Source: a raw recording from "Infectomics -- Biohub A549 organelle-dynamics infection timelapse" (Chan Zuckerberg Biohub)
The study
Live human A549 lung adenocarcinoma cells carrying fluorescent reporters are imaged over time by combined label-free and light-sheet fluorescence microscopy (Mantis), uninfected or infected with dengue or Zika virus at MOI 5. Each condition has one well with 81 fields.

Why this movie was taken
It is one of many fields collected as a resource on cell and organelle dynamics during infection, and was not chosen for any event. This well received no virus or vehicle. Left panel: fluorescence, green = CAAX-mScarlet (plasma membrane), magenta = H2B-IFP (nucleus). Right panel: label-free phase of the same field, one plane. There are 11 frames, 120 min apart, from 5 h to 25 h after the other wells were infected (taking the archive's time as that of the first frame); 0.260 µm per pixel. The fluorescence is a projection that may not span the cells' full depth, shown at fixed contrast with gamma 0.7; the brightest parts can saturate. Bleaching, drift and focus are not corrected. Fields of one well may overlap, so they are not independent replicates.

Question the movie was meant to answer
How do the shape, arrangement, membrane and nuclei of uninfected A549 cells behave over these 20 h, as a reference for the infected wells?

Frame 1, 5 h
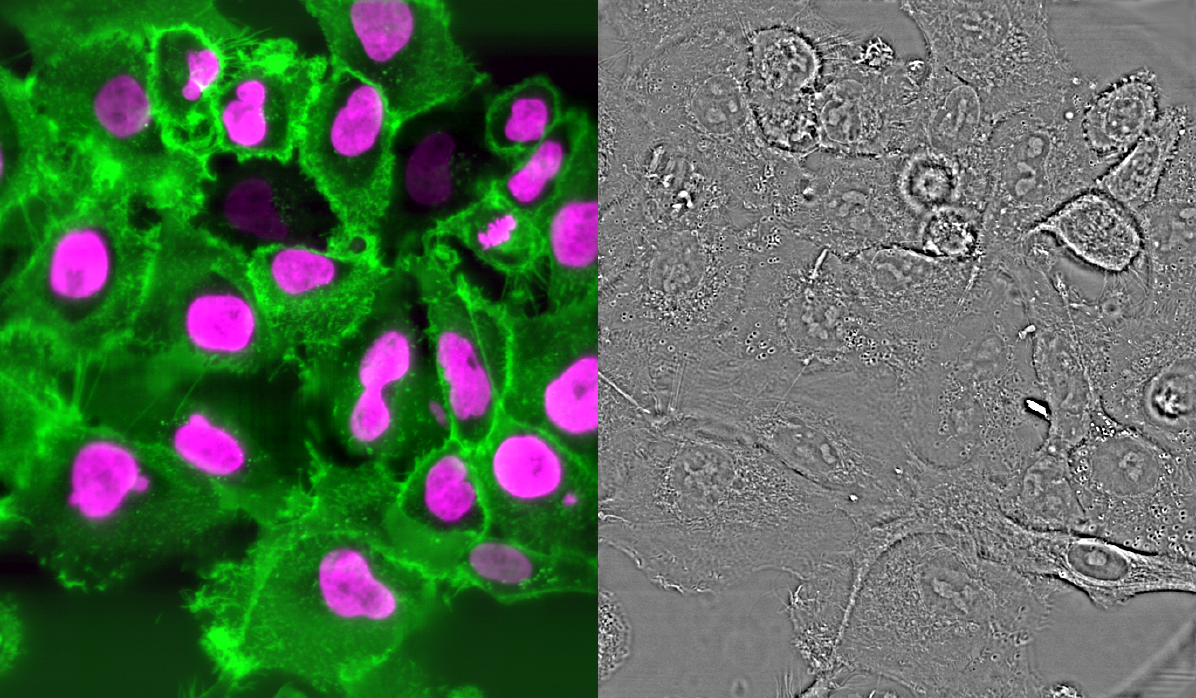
These are A549 cells, a lung adenocarcinoma line of epithelial origin that grows as a spread, motile sheet and divides roughly once a day in culture. CAAX-mScarlet carries a lipid anchor that holds it in the inner leaflet of the plasma membrane, so it reports cell outlines, ruffles and fine protrusions. H2B-IFP is built into nucleosomes and reports chromatin, including mitosis and nuclear damage. With no virus present, this field sets the baseline for shape, movement, division and death against which infected cells can be judged.

At 5 h the cells form an incomplete sheet, flattened and overlapping in places, with open substrate beside the lower cells. Their ragged, CAAX-rich margins and thin fibres between neighbours suggest active protrusion and retraction, though one frame cannot show movement. Most cells are in interphase, with smooth nuclei and nucleoli visible in phase. One rounded cell at the right has compact, jagged chromatin, probably prometaphase or metaphase. Several nuclei are lobed or budded, one is dumbbell-shaped, and small H2B bodies resemble micronuclei, so nuclear irregularity here needs no virus. Two cells are very dim in both reporters although phase shows intact cells there, most likely reflecting uneven expression. Two round bodies, roughly 10 to 15 µm across and without clear H2B, sit on the middle of the sheet. They may be loosely attached rounded cells lying above the imaged depth, or dying cells.

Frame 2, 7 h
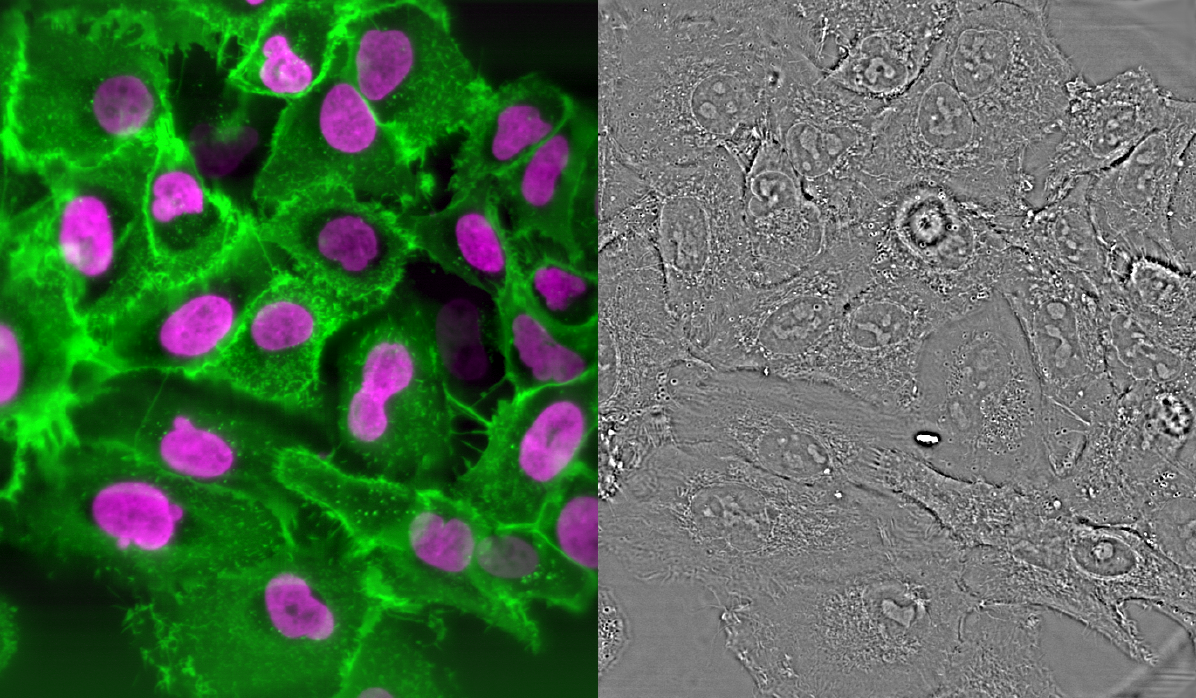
The sheet gains a spread cell in its middle, while its other cells change places. Where the lower of the two round bodies sat at 5 h, with no H2B beneath it, a flattened cell now shows an interphase nucleus about 16 µm long and a broad CAAX margin. No neighbour of matching H2B brightness has gone missing, so a rounded cell has probably attached and spread there, though a 2 h gap leaves that an inference. The other round body persists above it.

The cell seen in mitosis at 5 h has left that state. No condensed figure remains there, and two compact, single-lobed or irregular interphase nuclei now lie nearby. They may be its daughters, but the gap is too long to trace them. The two rounded cells at the right edge have flattened, restoring spread contacts.

The dim-reporter cells have probably moved in opposite directions by about a nuclear length or more, and phase still shows intact cells there, supporting low expression over damage. Near one, a neighbour's edge carries taut, CAAX-rich fibres, probably retraction fibres or stretched adhesions. Below, a cell has sent a long process across its neighbours, presumably by actin-driven protrusion.

The dumbbell nucleus and two budded nuclei persist. Telophase lasts minutes, so these are stable interphase shapes, though the dumbbell could be two overlapping nuclei. H2B is dimmer overall, which may be bleaching or focus rather than chromatin loss.

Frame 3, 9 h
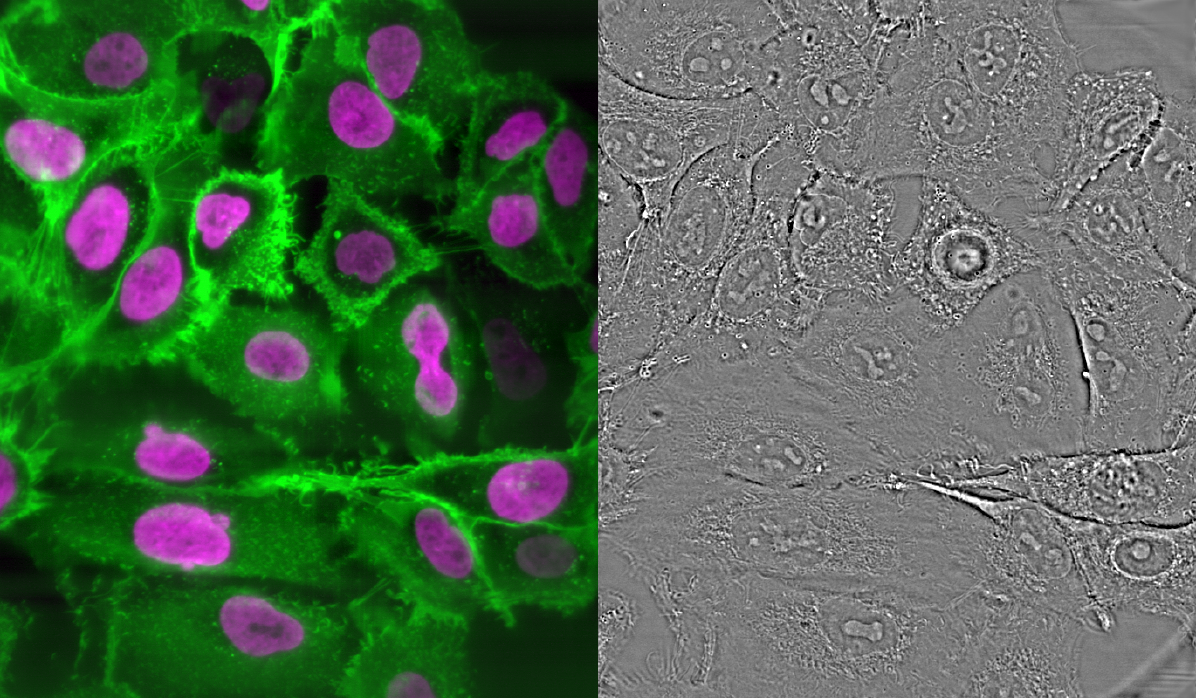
The sheet keeps remodelling by cells pulling in and reattaching, with no mitotic figure visible. The central cell has contracted from a broad shape to a diamond with a dense, CAAX-rich rim. Thin fibres still tie it to its right-hand neighbour, and a small gap has opened on its left, so actomyosin contraction is probably outpacing adhesion release. The cell across the gap carries a heavily ruffled, spiky margin facing it, a sign of active protrusion. Lower down, the blunt process seen at 7 h is gone. In its place are taut membrane strands leading to a tapered neighbour whose nucleus has shifted toward them, though the two-hour gap hides whether one cell withdrew or the other extended.

The dumbbell nucleus has lengthened from about 27 to 30 µm and its neck has narrowed from about 8 to 6 µm, while both lobes keep decondensed chromatin and nucleoli. The continuous H2B across the neck makes two overlapping nuclei less likely. A neck this wide is broad for a chromatin bridge, which is usually a thin strand, so a single nucleus joined since an earlier faulty division is the likelier origin. Cell spreading or cytoskeletal pulling may be stretching it; in human cells whose daughter nuclei are joined by a bridge, the LINC complex and actin do put the nuclei under tension (PMC12528419).

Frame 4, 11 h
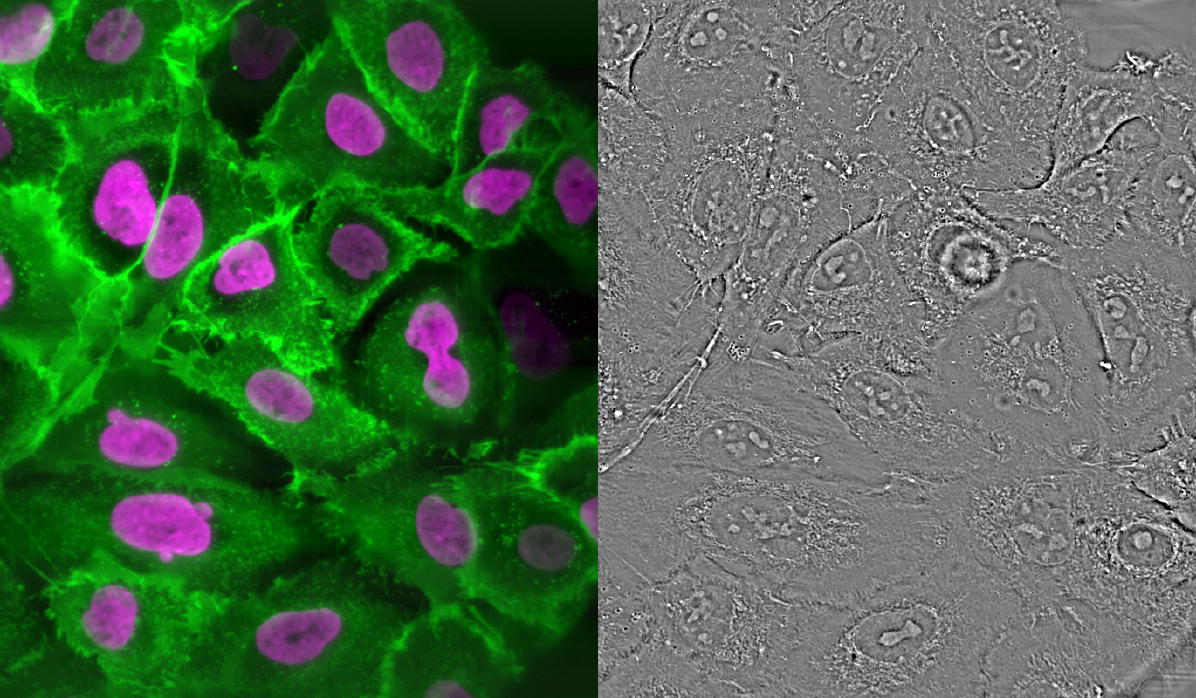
The sheet closes one gap while other contacts let go, again without a visible mitotic figure. The ruffled cell beside the central cell has moved toward it, and the two margins now meet where open substrate lay at 9 h. Protrusion followed by contact is the likely cause. The cell below has changed from a flat polygon to an elongated form with spiky, CAAX-rich edges, suggesting renewed polarisation. At the lower right, the tapered cell has withdrawn almost out of the field and its strands are largely gone, so in this interval retraction won.

On the left, two neighbouring nuclei have come together and flatten against their shared boundary, which CAAX marks as a taut line. Crowding or cortical tension is probably shaping the nuclei.

The dumbbell nucleus has not lengthened further. It is slightly shorter, its lobes are rounder and its neck remains continuous, so the earlier stretch looks like reversible deformation rather than progressive separation. Both budded nuclei persist.

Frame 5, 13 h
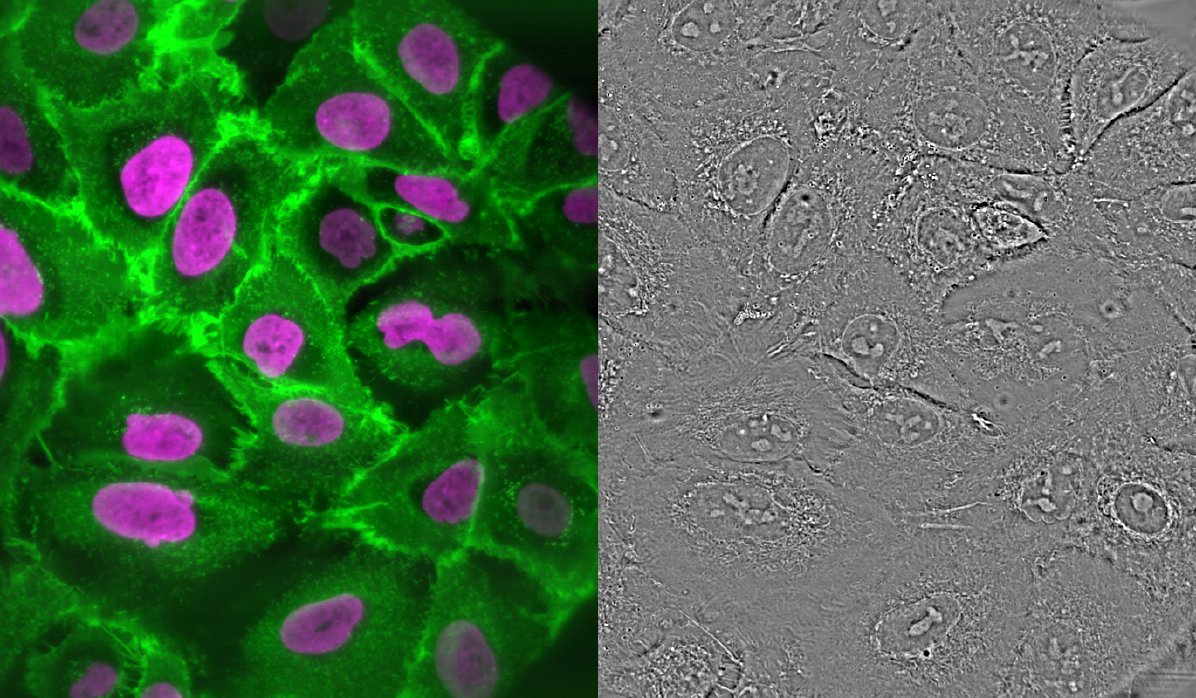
The cells on the left release tension while staying in contact. The taut CAAX cable between the two apposed nuclei has given way to a looser, ruffled border, its fibrous extension is gone, and both nuclei have become smooth ovals slightly apart. This supports the idea that tension or crowding was flattening them. The neighbour below has moved down by about a nuclear length and spread, so protrusion and new contact probably replaced the strained attachments.

The round body that sat over the central cell through 11 h is gone, and beside that cell CAAX now rings a small compartment with rough, high-contrast material in phase and a small patch of H2B. The simplest account is that the body was a rounded cell now settling into the sheet, with most of its chromatin still above the imaged depth. A dying cell being squeezed between its neighbours is the alternative. The adjacent nucleus is elongated alongside it.

The dumbbell nucleus has swung toward horizontal and its neck is thicker, about 7 µm, strengthening the case for reversible deformation. The upper budded nucleus shows its bud less distinctly, while the lower one keeps both. No mitotic figure is visible, and the dim-reporter cell at the right is no longer recognisable, probably having left the field.

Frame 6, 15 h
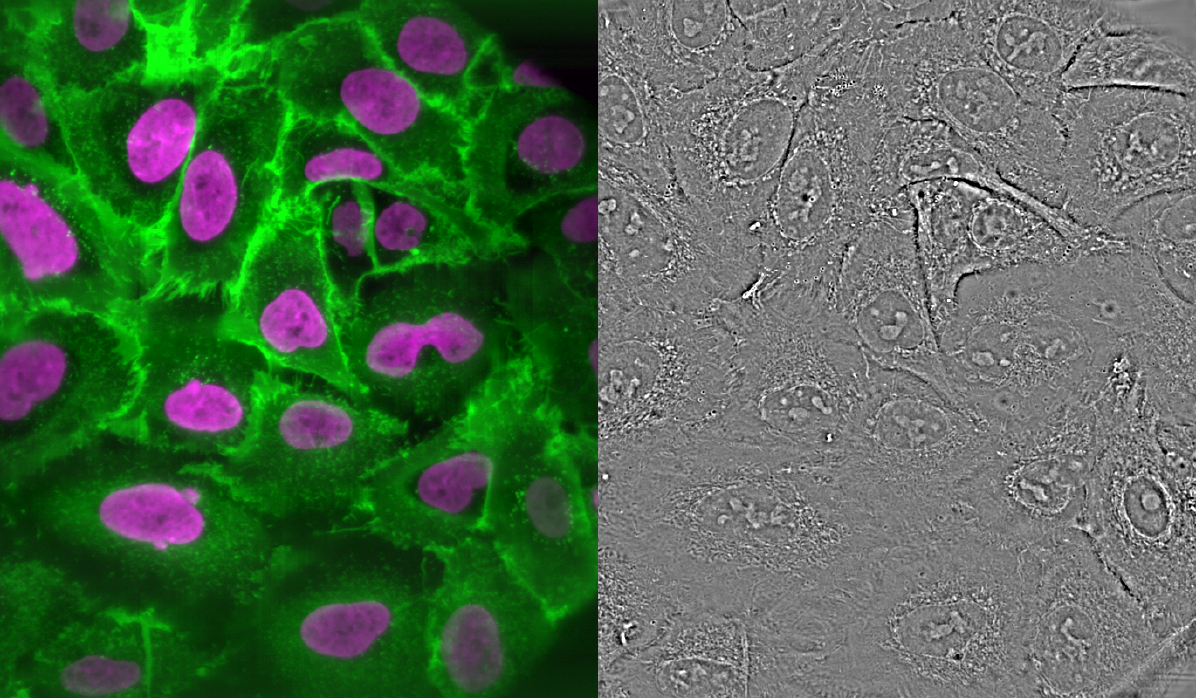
The crowded cluster beside the central cell gains a spread cell. Where a small H2B patch sat in its CAAX ring at 13 h there is now a fuller nucleus of about 140 µm², with nucleoli in phase, inside a triangular, sharply edged contour. H2B in view there has risen about fivefold, more than the chromatin itself could change in 2 h, so a living, rounded cell has probably flattened down into the imaged depth. The gap between frames leaves its identity uncertain. The elongated nucleus has probably shifted up and left and become a crescent, its concave face lying along a CAAX-rich border, as if pressed by its neighbour. A membrane sheet or fold crosses the dim lobed nucleus, suggesting overlapping cells.

The dumbbell's neck has thinned to about 6 µm and bent again while its lobes stay decondensed, fitting repeated elastic deformation. The lower budded nucleus keeps both buds. Elsewhere, a cell moves in from the left and spreads behind a spiky margin, and at the upper right a cell partly outside the fluorescence field has gained a thick phase rim, so it is contracting or beginning to round. No mitotic figure is visible.

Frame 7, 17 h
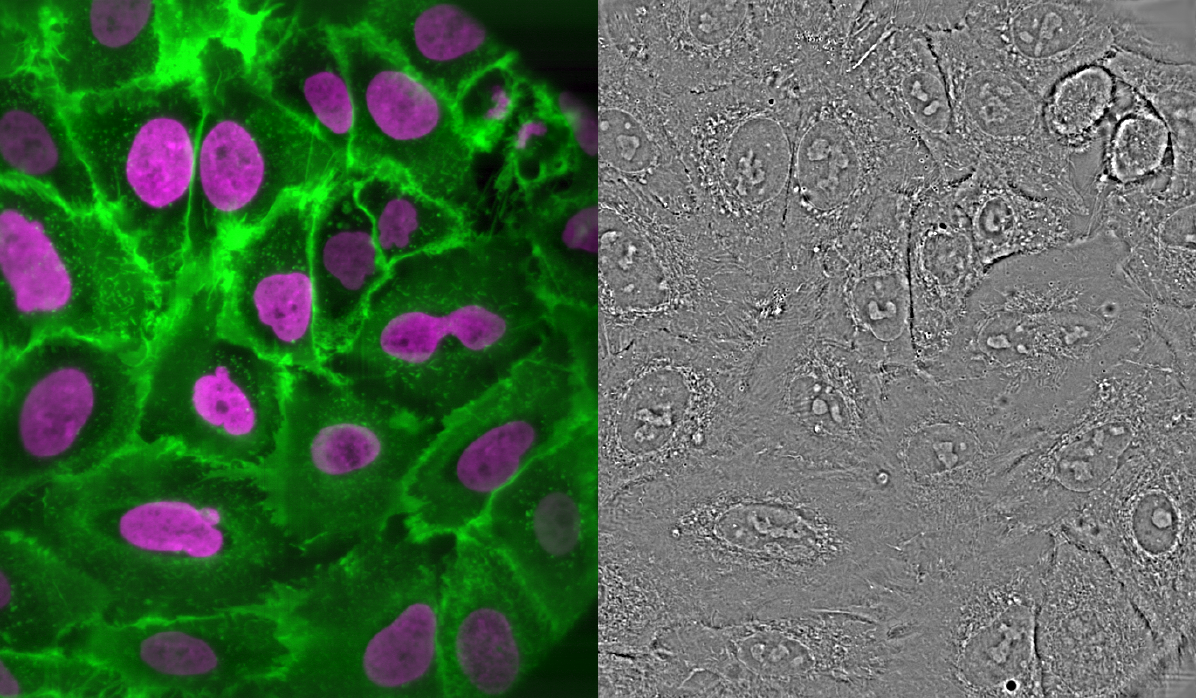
The main event is at the upper right, where two rounded, similar-sized cells now sit side by side, each with a thick bright rim in phase, a CAAX outline and a small, ragged patch of H2B. These are probably daughters shortly after division. Their mother is uncertain: the spread interphase nucleus that lay there at 15 h is gone or displaced to the field edge, where a nucleus now lies, and the contracted cell just above it is the other candidate. Rounded cells may rise above the imaged depth, which could leave their chromatin looking small, and separate rounding or early death remains possible. Daughters should respread.

The crowded cluster near the middle relaxes. The membrane fold is gone, the dim lobed nucleus of the central cell has become fuller, and the crescent nucleus has probably moved up and regained an oval shape, which fits reversible compression. Load persists beside it: in the neighbour on the left, the cell that carried the ruffled margin earlier, the nucleus is now flat along a straight CAAX-rich border.

Further left, the two ovals have slid level across a taut junction. The dumbbell has straightened, its lobes still joined, and both lower budded nuclei keep a bud.

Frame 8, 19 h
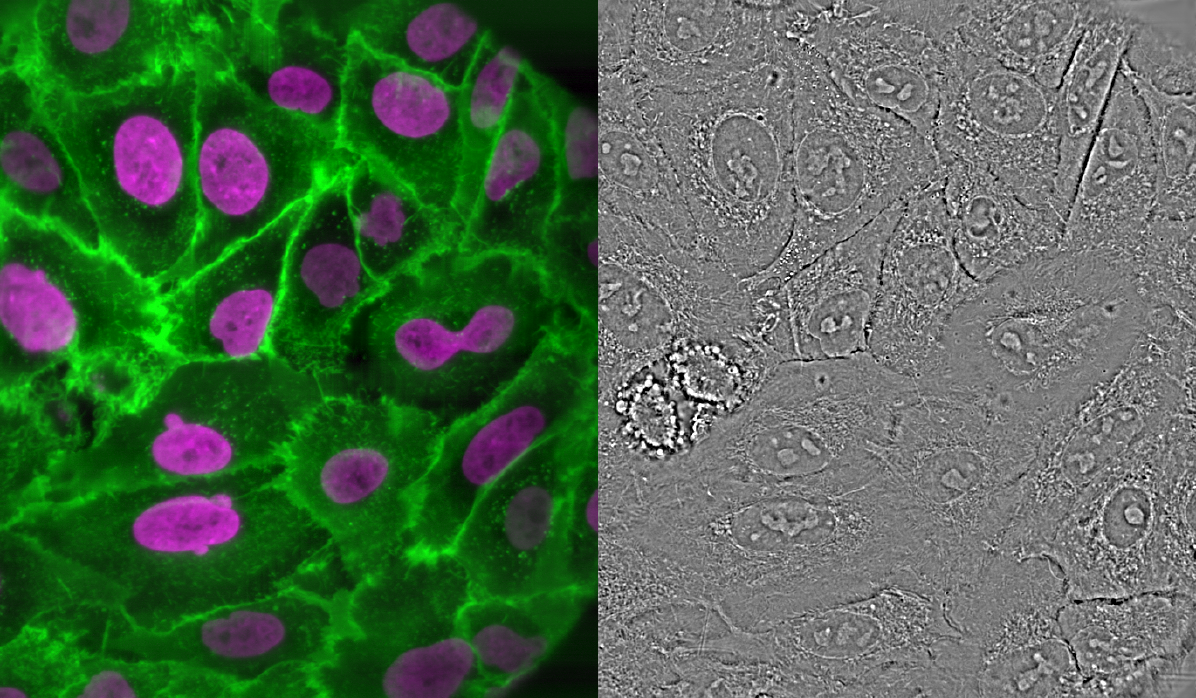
The upper-right pair has respread, as daughters should: two smaller, elongated cells now lie flat across a straight shared border, each with a smooth H2B nucleus and nucleoli in phase. This supports division over death at 17 h, and makes the ragged H2B seen then more likely a limit of imaging depth than damaged chromatin.

A second division has probably occurred on the left. The large interphase cell there has been replaced by two adjoining rounded cells with blebbed, bright rims in phase, convoluted CAAX and only faint H2B patches. Cortical blebbing is common as cells exit mitosis, but apoptosis would also bleb; respreading would settle it.

Beside them, the budded cell has spread a broad, smooth lamella, and its nucleus has moved down and turned with the bud intact, perhaps using space freed by its neighbour's rounding. Above, diffuse, ruffled overlaps have sharpened into straight, CAAX-rich junctions, suggesting tension along settled contacts. The dumbbell bends again, its lobes still joined.

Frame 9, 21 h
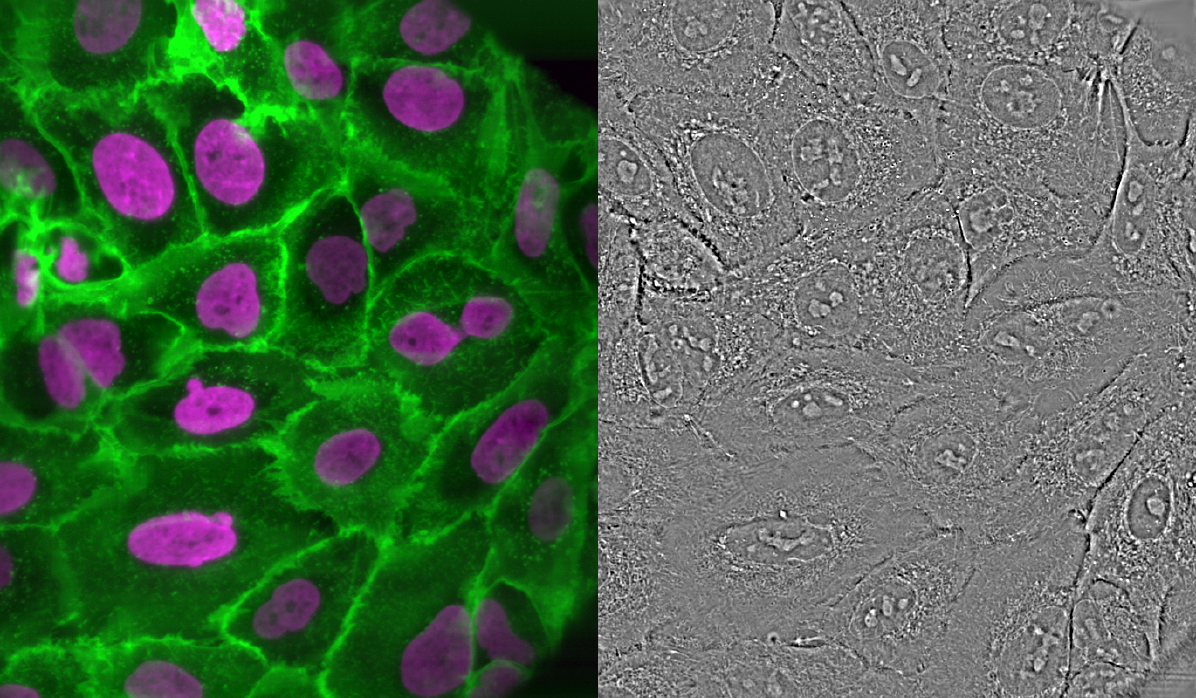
The left-hand pair has probably completed division. The rounded, blebbing cells are gone, and two interphase nuclei now lie pressed together close to that spot, with nucleoli in phase. This respreading favours mitotic exit over apoptosis at 19 h, although the border between the two is faint and overlap is possible.

Just above, the large interphase nucleus has been replaced by two small, irregular H2B bodies on either side of a dense CAAX border. The best reading is another division, with daughter nuclei yet to expand and smooth. The cells were not followed through it, so the assignment of pairs is provisional.

As these cells reoccupy substrate, the budded neighbour has lost its broad lamella and narrowed, while its bud persists. At the upper right, the earlier daughters no longer share their straight border: one has probably moved down and elongated, leaving fibres suggestive of retraction, and the other is not identifiable. The dumbbell is stretched, about 33 µm long, and its neck has thinned to about 4 µm, the narrowest so far. H2B still runs through the neck, so the lobes remain joined, but this frame alone could not exclude that they are starting to part.

